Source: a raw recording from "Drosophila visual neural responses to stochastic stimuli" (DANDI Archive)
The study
Neurons of the motion-detection circuit in the optic lobe of living fruit flies were imaged by two-photon microscopy while the flies viewed visual stimuli. T4 (light edges) and T5 (dark edges) are direction-selective cells. T4 receives excitation from Mi1 and Tm3 and inhibition from Mi4 and the amacrine cell CT1. The authors manipulated single cell types to ask how input timing sets the speed tuning of motion detection.

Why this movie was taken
It is one of many recordings, not chosen for what it shows, and may be uneventful. This female fly has CT1 synapses blocked by tetanus toxin; T4 and T5 express GCaMP6f (brighter when calcium rises). Left: fluorescence at fixed contrast. Right: dF/F against each pixel's 25th percentile in this clip, -59.1% (black) to +757.7% (white), dim pixels damped. It covers 0-59.69 s in 195 frames, each averaging 4 raw frames (1-780 of 12762), timed at the stated 13 Hz (a header says 3 Hz, taken as an error). 1 px smoothing, enlarged 2x; scale not recorded. Stimulus content and times are not stored. Horizontal stripes or uniform flicker are probably stray stimulus light. Stored frames appear already motion-corrected, so black margins or jumps can occur; one raw frame was moved back. The picture may be rotated or mirrored.

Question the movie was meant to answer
With CT1 output blocked, does T4/T5 calcium change during the session, and if so where, when and how strongly?

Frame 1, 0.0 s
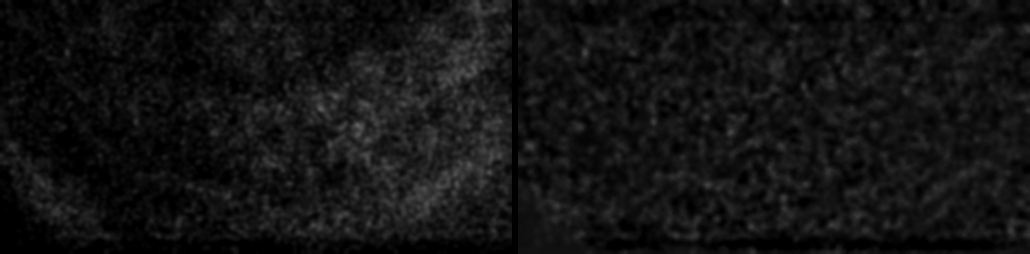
T4 and T5 turn patterns of light into direction signals, and this movie reads their calcium through GCaMP6f in a living fly. T4 dendrites in the medulla compare fast excitation from Mi1 and Tm3 with inhibition from Mi4 and CT1 coming from a neighbouring point in visual space. T5 does the equivalent for dark edges in the lobula, where other work shows that CT1 also contacts it. Both send axons to the lobula plate, whose four layers each carry one preferred direction. When edges move the preferred way, excitation arrives ahead of the offset inhibition, so the cell depolarises and calcium enters.

Here tetanus toxin, which cleaves synaptobrevin, should stop vesicle release from CT1 while leaving Mi4 inhibition of T4 in place. The question is what T4/T5 responses look like without CT1's share.

At the start the population is quiet: GCaMP6f is faint in diffuse bands, probably sheets of fine T4/T5 neurites in optic-lobe neuropil, and dF/F shows only fine speckle with no coherent active patch, as expected from photon noise at low calcium. I cannot assign layers or single cells from this frame. Nor does the quiet prove that no stimulus is present, since its timing is unknown.

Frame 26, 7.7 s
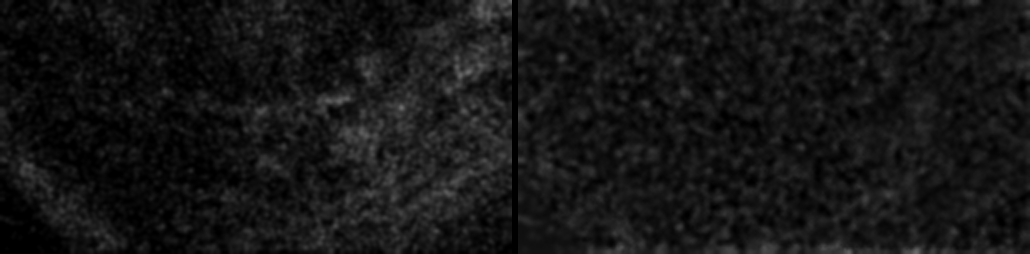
Most T4 and T5 cells stay near baseline over these first eight seconds. The exception comes early: a small group at one margin of the neuropil brightens by 0.3 s, peaks at 0.6 s with dF/F of roughly 330%, and is back at baseline by about 2 s. This may be a brief calcium response to the display or scanner starting, since a control fly from the same study is also active at 0.3 s. After that, dF/F is unstructured speckle, with no patch that builds and fades in neighbouring neurites. An isolated bright point at about 3.7 s is gone in the next view and fits noise better than calcium.

A thin streak of GCaMP6f-labelled neurite and a brighter clump of neuropil become distinct within the first second, then persist without a matching dF/F rise. The tissue probably settled into place, so these look like resting reporter in denser processes rather than newly active cells.

Losing CT1 output has not produced obvious spontaneous bursts here. The faint glow outside the tissue, probably stray light from the display, is flat, so overall screen brightness is probably steady and excitatory drive may be low; Mi4 may also be inhibiting T4. A steady calcium elevation would be hidden, since each pixel is compared with its own baseline.

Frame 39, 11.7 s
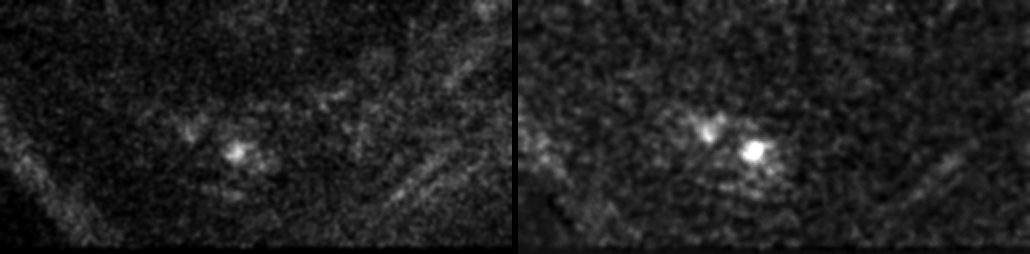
T4/T5 have left their quiet state, and they do so while the screen is probably brightening. From about 8.3 s a uniform glow climbs, reaching its plateau near 12 s; it rises as much outside the tissue as within it, so it is stray display light rather than GCaMP6f. Its gradual rise would suit a light edge crossing the screen. Calcium increases in separate places in turn. Thin parallel neurites of the oblique band brighten first. A compact spot beyond the band, at the neuropil margin, rises from 8.6 s, peaks near 9.8 s at a dF/F above 400%, and fades by about 11.4 s. A diffuse patch on the far side, away from the band, appears at 10.8 s. From there activity moves inward, and by 11.7 s two compact spots dominate, the brighter near the top of the dF/F range, while the band's streaks have weakened.

This order suits a moving edge exciting successive retinotopic columns, with small groups of terminals or dendrites opening their calcium channels. Excitatory drive then still reaches T4/T5 without CT1 release. A control fly from the same study shows a sweep at nearly the same time, which favours shared visual drive over a focal shift. The newest spots have yet to decay in place.

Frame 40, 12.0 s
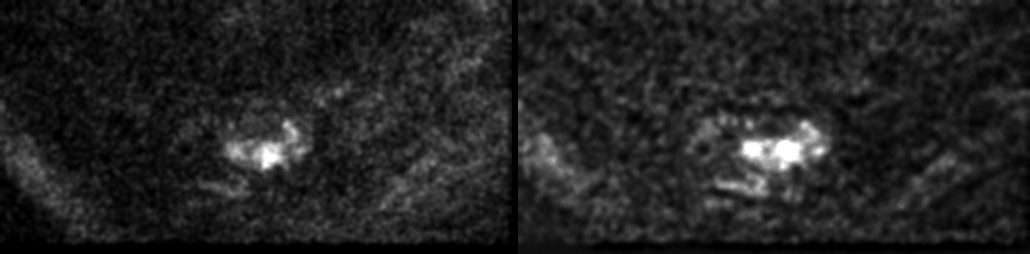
T4/T5 activity is spreading along the neuropil, toward the side of the oblique band. The first of the two spots has faded in place to a dim patch within about 0.3 s, its neighbour stays bright, and a new, equally strong spot has lit beyond it with a short curved arc of neurite. A thin looping process beneath, barely visible before, has also brightened, and the patch at the opposite rim gains clear dF/F. This sequence of decay, persistence and onset suits an edge crossing neighbouring retinotopic columns: calcium channels open in each group as excitation arrives, then calcium is cleared and GCaMP6f dims.

The tissue does shift slightly here, but across the direction of spread and by much less than the advance of the activity, so sideways drift explains this poorly. A change of focal plane remains possible, since one could reveal different processes.

If this is visually driven, T4/T5 can still give local, short-lived responses without CT1 release, perhaps helped by Mi4 for T4. Whether they are larger or less direction-selective than normal needs matched control flies.

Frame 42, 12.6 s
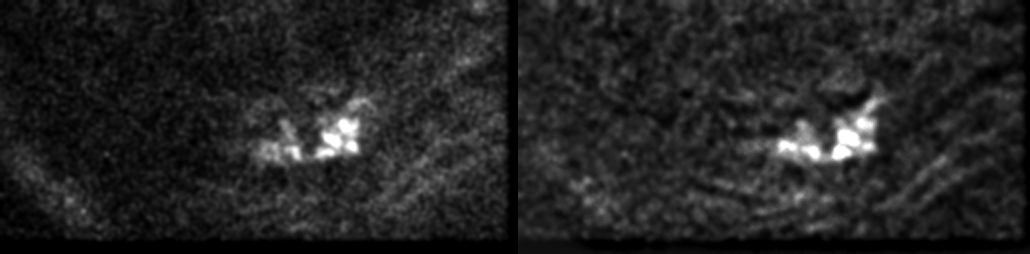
T4/T5 activity keeps advancing toward the oblique band, with earlier sites dimming as new ones rise. By 12.3 s the first spot has nearly gone while the middle spot and those beyond it have merged into one strong patch and the short curved neurite peaks. By 12.6 s that patch has fallen to two smaller spots and the curved neurite has dimmed in the same position. Beyond a dark gap, a new cluster of four or so spots and an oblique process has switched on.

The spots are probably varicosities or terminals of a few T4/T5 cells, recruited as an edge crosses successive columns. The neuropil is displaced most at this moment and the band's streaks have changed, so a focal shift may still decide which neurites are visible. It cannot easily account for activity that has now crossed more than a quarter of the imaged width in about 1.2 s, always in one direction.

The stray glow from the display has just reached its plateau, as it would when a light edge finishes brightening the screen, and a control fly shows a similar sweep over these same seconds. Visual drive is therefore likely, mainly of T4 if the edge is light, but the effect of CT1 loss cannot be isolated.

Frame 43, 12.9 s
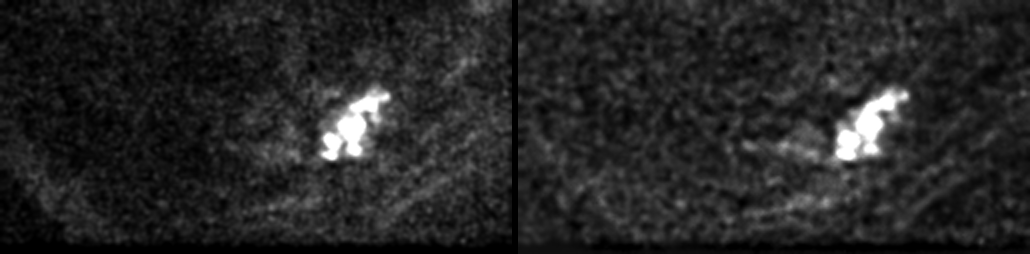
T4/T5 activity has now passed fully into the newer cluster. The two spots that trailed it at 12.6 s have collapsed to a faint haze, while the cluster's four spots brighten and partly merge almost where they were. Calcium also rises along the oblique process beyond them, which was dim before and now ends in a small bright bead closer to the band. Because the same spots strengthen in place, calcium entry explains them better than sideways drift. The beaded shape suggests varicosities along neurites of one or a few cells, probably recruited as excitation reaches neighbouring columns.

The trailing spots lost most of their signal in about 0.3 s, which is fast for GCaMP6f, so a slight focal shift may be adding to calcium clearance; the band's streaks have weakened too. Strong, confined responses therefore seem to survive the CT1 block, but the brightest spots saturate the display, so their peak cannot be judged.

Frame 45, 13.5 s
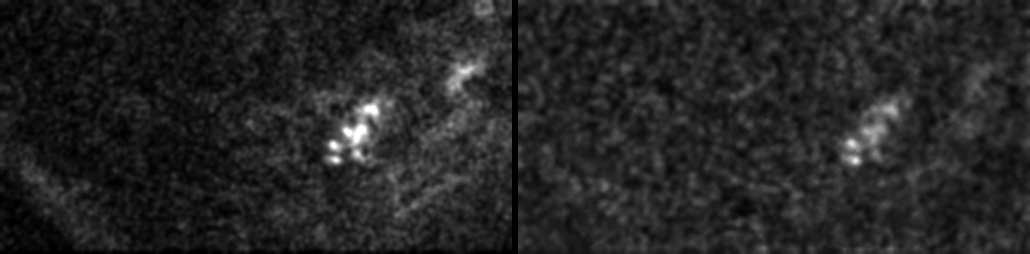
T4/T5 calcium is now falling in the varicosity cluster, while the sweep passes on to a densely labelled process beyond it. The cluster dims over two steps, about 0.6 s, keeping its arrangement while the merged mass separates into five or six varicosity-like spots. Its oblique process shortens as the bead at its tip fades. This probably means that excitation has passed, calcium channels have closed, and pumps and buffers are clearing calcium at a pace GCaMP6f can report. The pair of spots on the trailing side keeps the highest dF/F, whereas the middle spots stay bright in raw fluorescence with a smaller dF/F, so they probably hold more resting reporter.

The process ahead doubles in fluorescence between 12.9 and 13.5 s. Its dF/F looks modest only because its resting label is high. The rest of the neuropil has returned to its usual position by now, so calcium entering the next group explains this better than a focal shift. The edge seems to be leaving the cluster's receptive fields and reaching those of cells farther along. Without CT1 release, the cluster's response still begins to end promptly.

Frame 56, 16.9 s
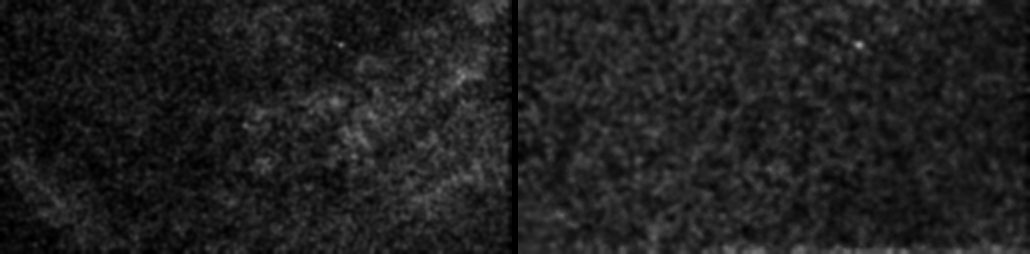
T4/T5 calcium returns close to baseline, with most of the fall over by 14.2 s. The varicosity-like spots keep their arrangement while their dF/F drops to a faint trace, as expected if calcium channels have closed and calcium is being pumped out and buffered. At 15.4 s the same spots recover slightly, most clearly the trailing pair, then fade again by 16.3 s. This may be a weak second calcium entry, far smaller than the first. The dense clump near the oblique band also dims and partly returns over these seconds with little dF/F, so small focal shifts could account for some of the rebound.

By 16.9 s the spots are only a dim haze, and dF/F has no coherent patch; a lone bright point elsewhere is probably noise. No new group has taken over, so the sequence has ended. Without CT1 release these cells still recover within seconds, without obvious prolonged firing, although Mi4 inhibition or simply loss of excitation could explain that.

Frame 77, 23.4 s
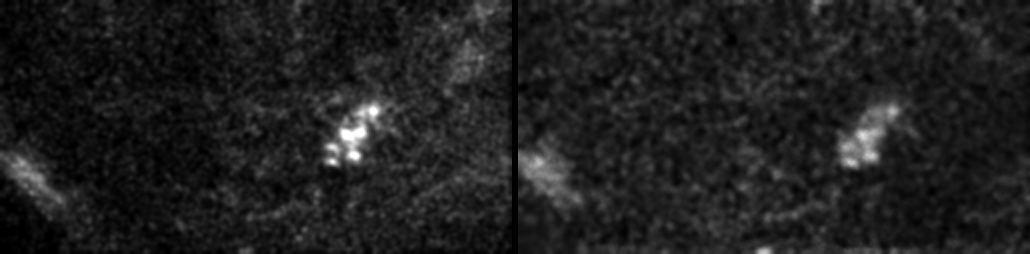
T4/T5 become active again after about three quiet seconds, this time as two separate responses of the same small group of varicosities. The spots rise weakly from 19.7 s, peak at 20.3 s and have sunk into background by 22.2 s. By 23.4 s they light much more strongly in the same arrangement. Returning to baseline between two rises in place fits repeated calcium entry and clearance, probably because excitation reached the same columns twice.

The two rises probably differ in drive. The weak one comes while the stray glow of the display is steady. The strong one comes as that glow falls, from about 21.5 s, so the screen is probably darkening, perhaps behind a dark edge, which would favour T5. The patch at the opposite rim, far from the cluster, brightens at 23.1–23.4 s together with it and with clear dF/F. Two distant sites starting together, with no spread resolved between them, suggests wide-field drive or several edges rather than one edge crossing the columns.

The background pattern of the neuropil stays in register, so a focal shift explains this poorly. Without CT1 release these cells can respond repeatedly.

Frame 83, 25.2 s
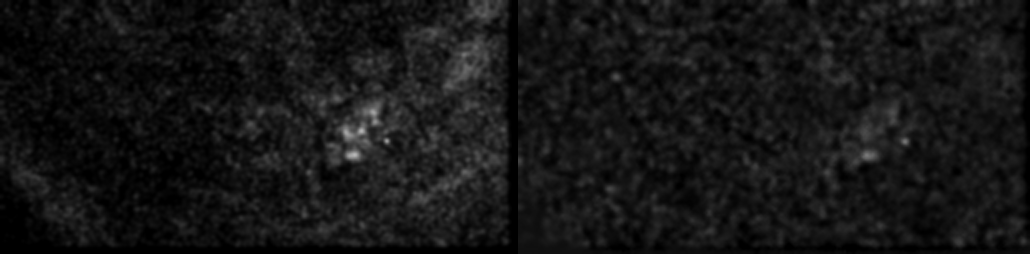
T4/T5 calcium climbs to a second strong peak in the varicosity cluster, then collapses, all while the falling glow indicates a darkening screen. The bead at the cluster's tip strengthens first. By 24.3 s the thin looping process beneath is at its brightest and appears to run up to the cluster, and at 24.6 s all the varicosities peak while that process is already fading. The thin neurite may peak earlier because its high surface-to-volume ratio lets calcium rise and clear quickly. If the link is real, the cluster could be the terminal of one cell or a few, rather than several columns as I first suggested.

The opposite rim fades from 23.4 s, and a weak patch deeper in the neuropil, between rim and cluster, peaks at 23.7 s. This order suits dark-edge motion passing from the rim side toward the cluster, although the cluster was already active when the rim peaked. A control fly shows a weak sweep over the same seconds.

The varicosities lose about half their signal by 24.9 s and leave only a faint dF/F trace at 25.2 s. The neuropil stays in register, so calcium clearance explains most of this. Without CT1 release, the response still ends promptly.

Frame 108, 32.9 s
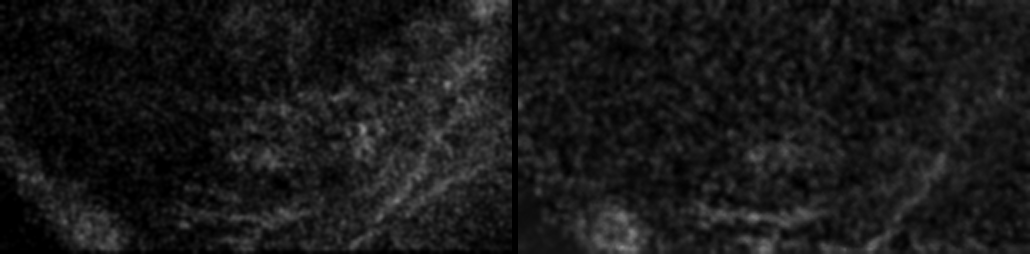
T4/T5 activity leaves the varicosity cluster and reappears in separate places, while the glow shows that screen brightness is low and nearly steady. The cluster is lost in haze by 26.5 s. From about 27 s neurites of the oblique band brighten modestly, with weak dF/F, and remain so for several seconds. Beaded neurites on the far side rise from 29.2 s and peak at 30.8 s. A compact oval patch deeper in the neuropil, at the site the first sweep crossed at 12 s, starts as a spot at 30.8–31.1 s, peaks at 31.7 s near the top of the dF/F range, and decays in place through 32.6 s. It therefore lasts close to two seconds, a pace that calcium entry and clearance in a few cells could produce.

By 32.9 s thin parallel neurites below it, a long oblique process and a patch at the opposite rim gain moderate dF/F. Calcium could be rising along several cells at once; small displacements near 32 s leave some room for a focal shift.

Brief, local responses thus occur in more than one group without CT1 release. The oval patch rises before the screen visibly brightens, so it may reflect spontaneous activity or local contrast that leaves mean brightness unchanged.

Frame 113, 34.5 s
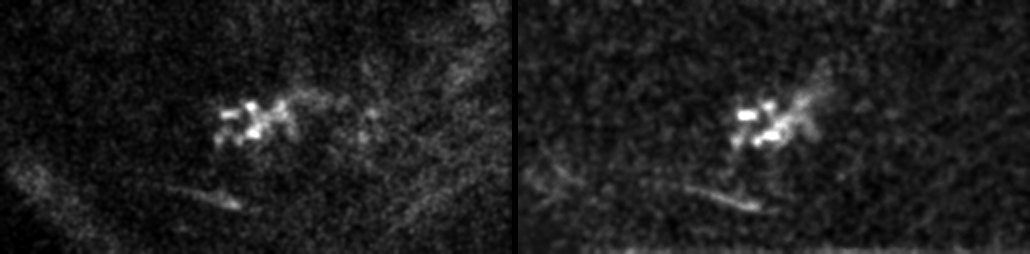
A T4/T5 arbor becomes bright as the screen brightens for a second time, the stray glow climbing from about 33 s. The parallel neurites and rim patch first lose their signal by 33.5 s. The dense clump near the oblique band then sharpens at 33.8 s with little dF/F, a branched process appears beside it at 34.2 s, and within another 0.3 s about five varicosities flare along that process on the side away from the band. The thin process beneath lights almost together with them.

This is a different arbor from the cluster that dominated earlier, nearer the middle of the neuropil. Activity now spreads away from the band, opposite to the first light sweep, as it would if a light edge crossed the same columns in reverse. T4 would then be the likelier source.

The plane could instead be sliding through an arbor that is bright at rest, but the rest of the neuropil keeps its pattern and shifts very little. A control fly from the same study also shows a sweep at this moment in reverse of its own first one. Calcium entry driven by vision is therefore the better reading, still without showing what CT1 loss changes.

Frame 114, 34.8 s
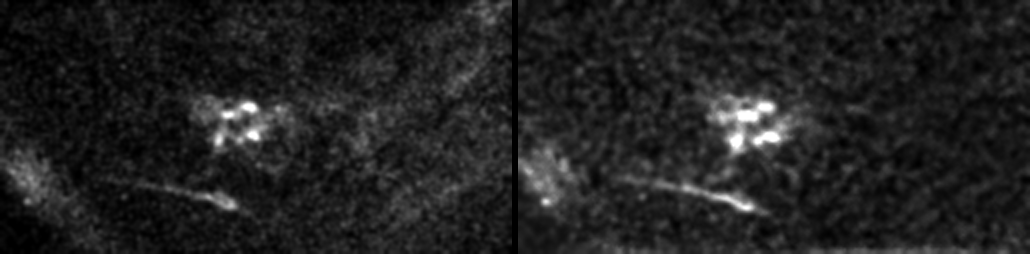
The T4/T5 arbor stays bright, but the signal shifts within it, away from the oblique band. The branched process on the band side falls to a faint haze in 0.3 s. Meanwhile the five varicosities hold their positions and brighten, most clearly the one nearest the lower process, and fine, loop-like neurites appear around them on the far side. The lower process also brightens over a longer stretch, and the patch at the opposite rim gains strong dF/F.

Calcium is probably clearing from the thin branch while it still accumulates in the varicosities and enters neurites farther along, as expected if excitation is crossing neighbouring columns in that direction. The branch is lost quickly for GCaMP6f, so a slight tilt of the plane could add to it. However, the varicosities stay fixed and the surrounding neuropil holds its usual pattern to within a small displacement, which argues against a large slide.

Several varicosities are saturated, so I cannot judge how much calcium entered. Strong, confined activation during a probable light edge thus survives the loss of CT1 output, but this alone says nothing about its direction selectivity.

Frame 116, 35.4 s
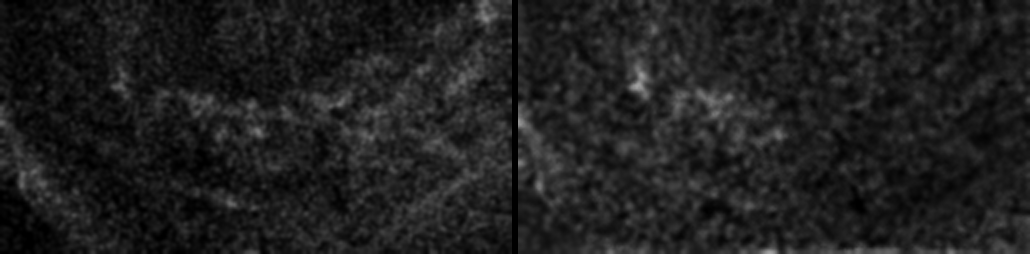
The T4/T5 arbor loses nearly all its signal within about 0.6 s as activity moves on to neurites farther from the oblique band. At 35.1 s the varicosities and the lower process dim sharply, but a ragged branch on the side away from the band brightens. By 35.4 s that branch is only haze, the lower process has almost no dF/F, and a small spot has appeared farther along in the same direction.

Excitation passing to neighbouring columns produces exactly this order, and the path runs opposite to the first light sweep. A control fly is sweeping in its own reverse direction over the same seconds, while the stray glow of the display is still climbing. A focal slide is less likely, because the diffuse resting neuropil keeps its pattern with only slight displacement through these frames; its greater visibility by 35.4 s follows from the bright arbor having gone. The rate of loss is fast for GCaMP6f, so a small contribution from movement cannot be excluded.

Calcium probably falls promptly in each group once excitation has passed, even without CT1 release. Mi4 inhibition, or simply the end of excitatory input, could explain that.

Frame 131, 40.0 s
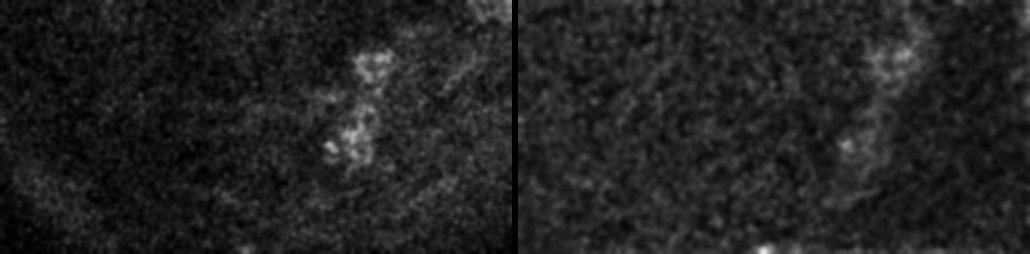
A T4/T5 arbor beside the dense clump, on its side away from the oblique band, becomes bright after about a second and a half of near-baseline calcium. Weak dF/F appears there at 37.2 s and grows into a compact patch with a first peak at 37.8–38.2 s. It falls back at 38.8 s, then reaches a higher peak at 39.4 s, about 400%, as a lobed arbor with a thin, curved neurite running from it toward the clump. By 40.0 s this arbor has dimmed into a ring of varicosity-like spots, the neurite is less distinct, and the clump, which lies where the earlier varicosity cluster responded, has brightened into a second cluster.

Two rises separated by a partial fall, in place and with the rest of the neuropil in register, fit repeated calcium entry better than a sliding plane. The two clusters may be parts of one cell, linked by that neurite. Electrical spread along so short a process takes milliseconds, so the delay between them would need separately timed inputs, or two cells.

The display glow finishes its rise near 38 s and is steady afterwards, so the second peak need not follow a brightness change. No effect of CT1 block is isolated.

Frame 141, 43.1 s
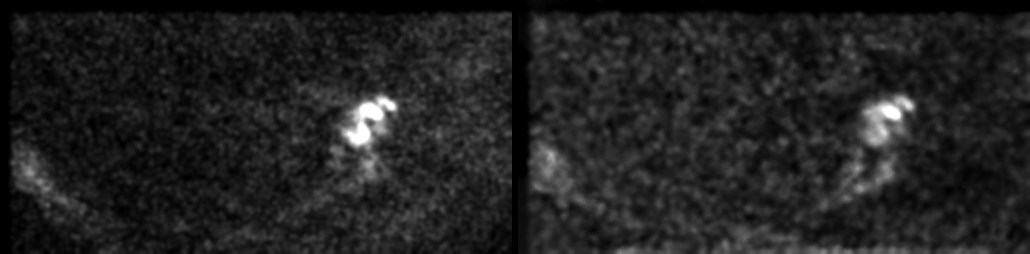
T4/T5 neurites brighten in three places in turn, and brain movement becomes a serious concern only for the last. The dense clump near the oblique band peaks at 40.3–40.6 s with moderate dF/F as the arbor above it fades, then resolves into parallel streaks and is almost gone by 41.5 s. Its varicosities match the cluster that responded earlier, and the neuropil is in register, so calcium entering the same few cells again is likely. The patch at the opposite rim brightens and dims with it. A separate short process farther out then sharpens at 41.8–42.5 s with weak dF/F; being densely labelled, it could be responding modestly or entering focus.

By 43.1 s that process has vanished and a compact row of varicosities is saturated, with a forked neurite beneath and the rim patch bright again. The group resembles the earlier cluster, but from 42.8 s the surrounding neuropil no longer matches its usual pattern, and a much wider motion-correction margin shows that the brain shifted at that moment. The distant rim patch rising alongside it also suits a changed plane, although shared drive could do the same. The display glow is steady throughout. The last peak therefore cannot measure how T4/T5 respond without CT1 release.

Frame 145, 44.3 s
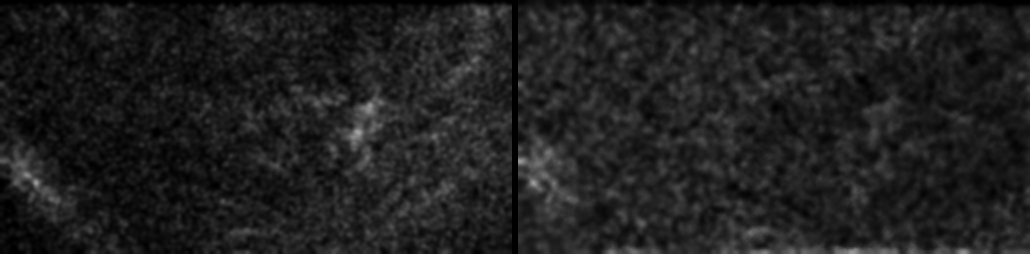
The T4/T5 varicosities lose their signal over about 1.2 s, a pace that GCaMP6f could follow if calcium channels have closed and calcium is being cleared. The decline is ordered. At 43.4 s the central varicosity is still saturated and even broader, while the forked neurite beneath gives way to fine loops. The lower lobe and loops then fade, the upper pair outlasts them at 43.7 s, and only a hooked remnant remains at 44.0 s. Thin neurites may clear calcium sooner than thicker varicosities.

However, the motion-correction margin narrows step by step as the signal falls, so the brain is returning to position at the same time. The loops replacing the fork also suggest a changing plane. By 44.3 s the remaining fluorescence at this site has almost no dF/F, as expected of resting reporter.

The rim patch stays bright, though its dF/F weakens somewhat. It therefore does not follow the cluster closely, which weakens the idea of shared visual drive. The decay still cannot show how quickly responses end without CT1 release.

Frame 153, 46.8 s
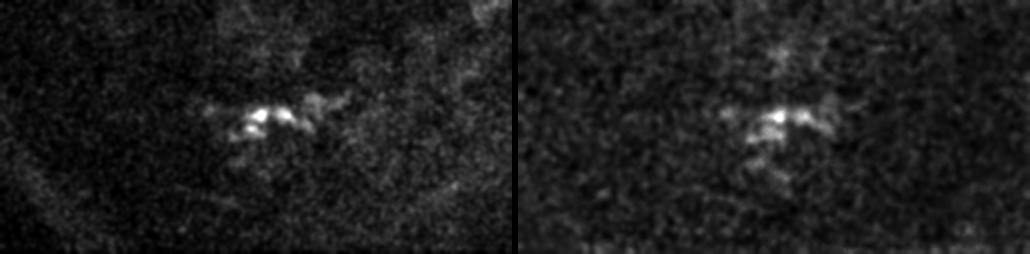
T4/T5 calcium signals stay near baseline for at least 1.2 s, then an arbor beside the dense clump becomes bright as the screen probably darkens for the second time: the stray display glow starts to fall at about 45 s. The rim patch loses much of its dF/F at 44.6 s and keeps fading when the arbor appears, so the two are not driven together. A bright spot near the oblique band at 44.6 s has no matching dF/F, so it is probably resting reporter or noise.

Two strong spots appear at 46.2 s. By 46.5 s a branched process with a long thin neurite stands out, with dF/F strongest at their junction. By 46.8 s that neurite and the junction have faded, while varicosities farther from the band have become very bright and a faint patch has appeared beyond them. Calcium is probably entering the varicosities as it clears from the thin neurite, as excitation moves away from the band. Dark-edge motion, acting mainly through T5, would produce this. The neuropil keeps its usual pattern with little displacement, and a control fly is active in the same seconds, so a sliding plane is the weaker explanation. What CT1 loss changes here remains unresolved.

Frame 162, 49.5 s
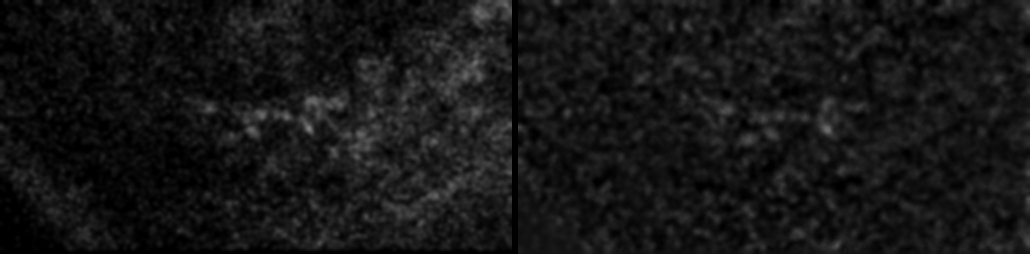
T4/T5 signal travels outward along the varicosities, away from the oblique band, then dies away. By 47.4 s the brightest varicosities have dimmed while those farther out gain dF/F. At 47.7 s only the outermost is very bright, and by 48.0 s it has faded in place. From 46.2 s the activity has crossed about a third of the imaged width in 1.5 s, in the same direction as the second light sweep, while the falling glow indicates a darkening screen. Excitation crossing successive columns, probably with a dark edge, explains this order better than a sliding plane, because the surrounding neuropil stays in register.

The return supports this. From 48.3 s the varicosities reappear in much the same arrangement as at 46.8 s, far dimmer and with only weak dF/F, and by 49.5 s a beaded outline remains with almost none. Because the same arbor appears to be in focus at two very different brightnesses, much of the 46.8 s peak was probably real calcium entry, since cleared. A short process near the band flickers at 48.3–48.6 s. Motion-driven calcium signals therefore seem to survive without CT1 release, but no effect of the block can be isolated.

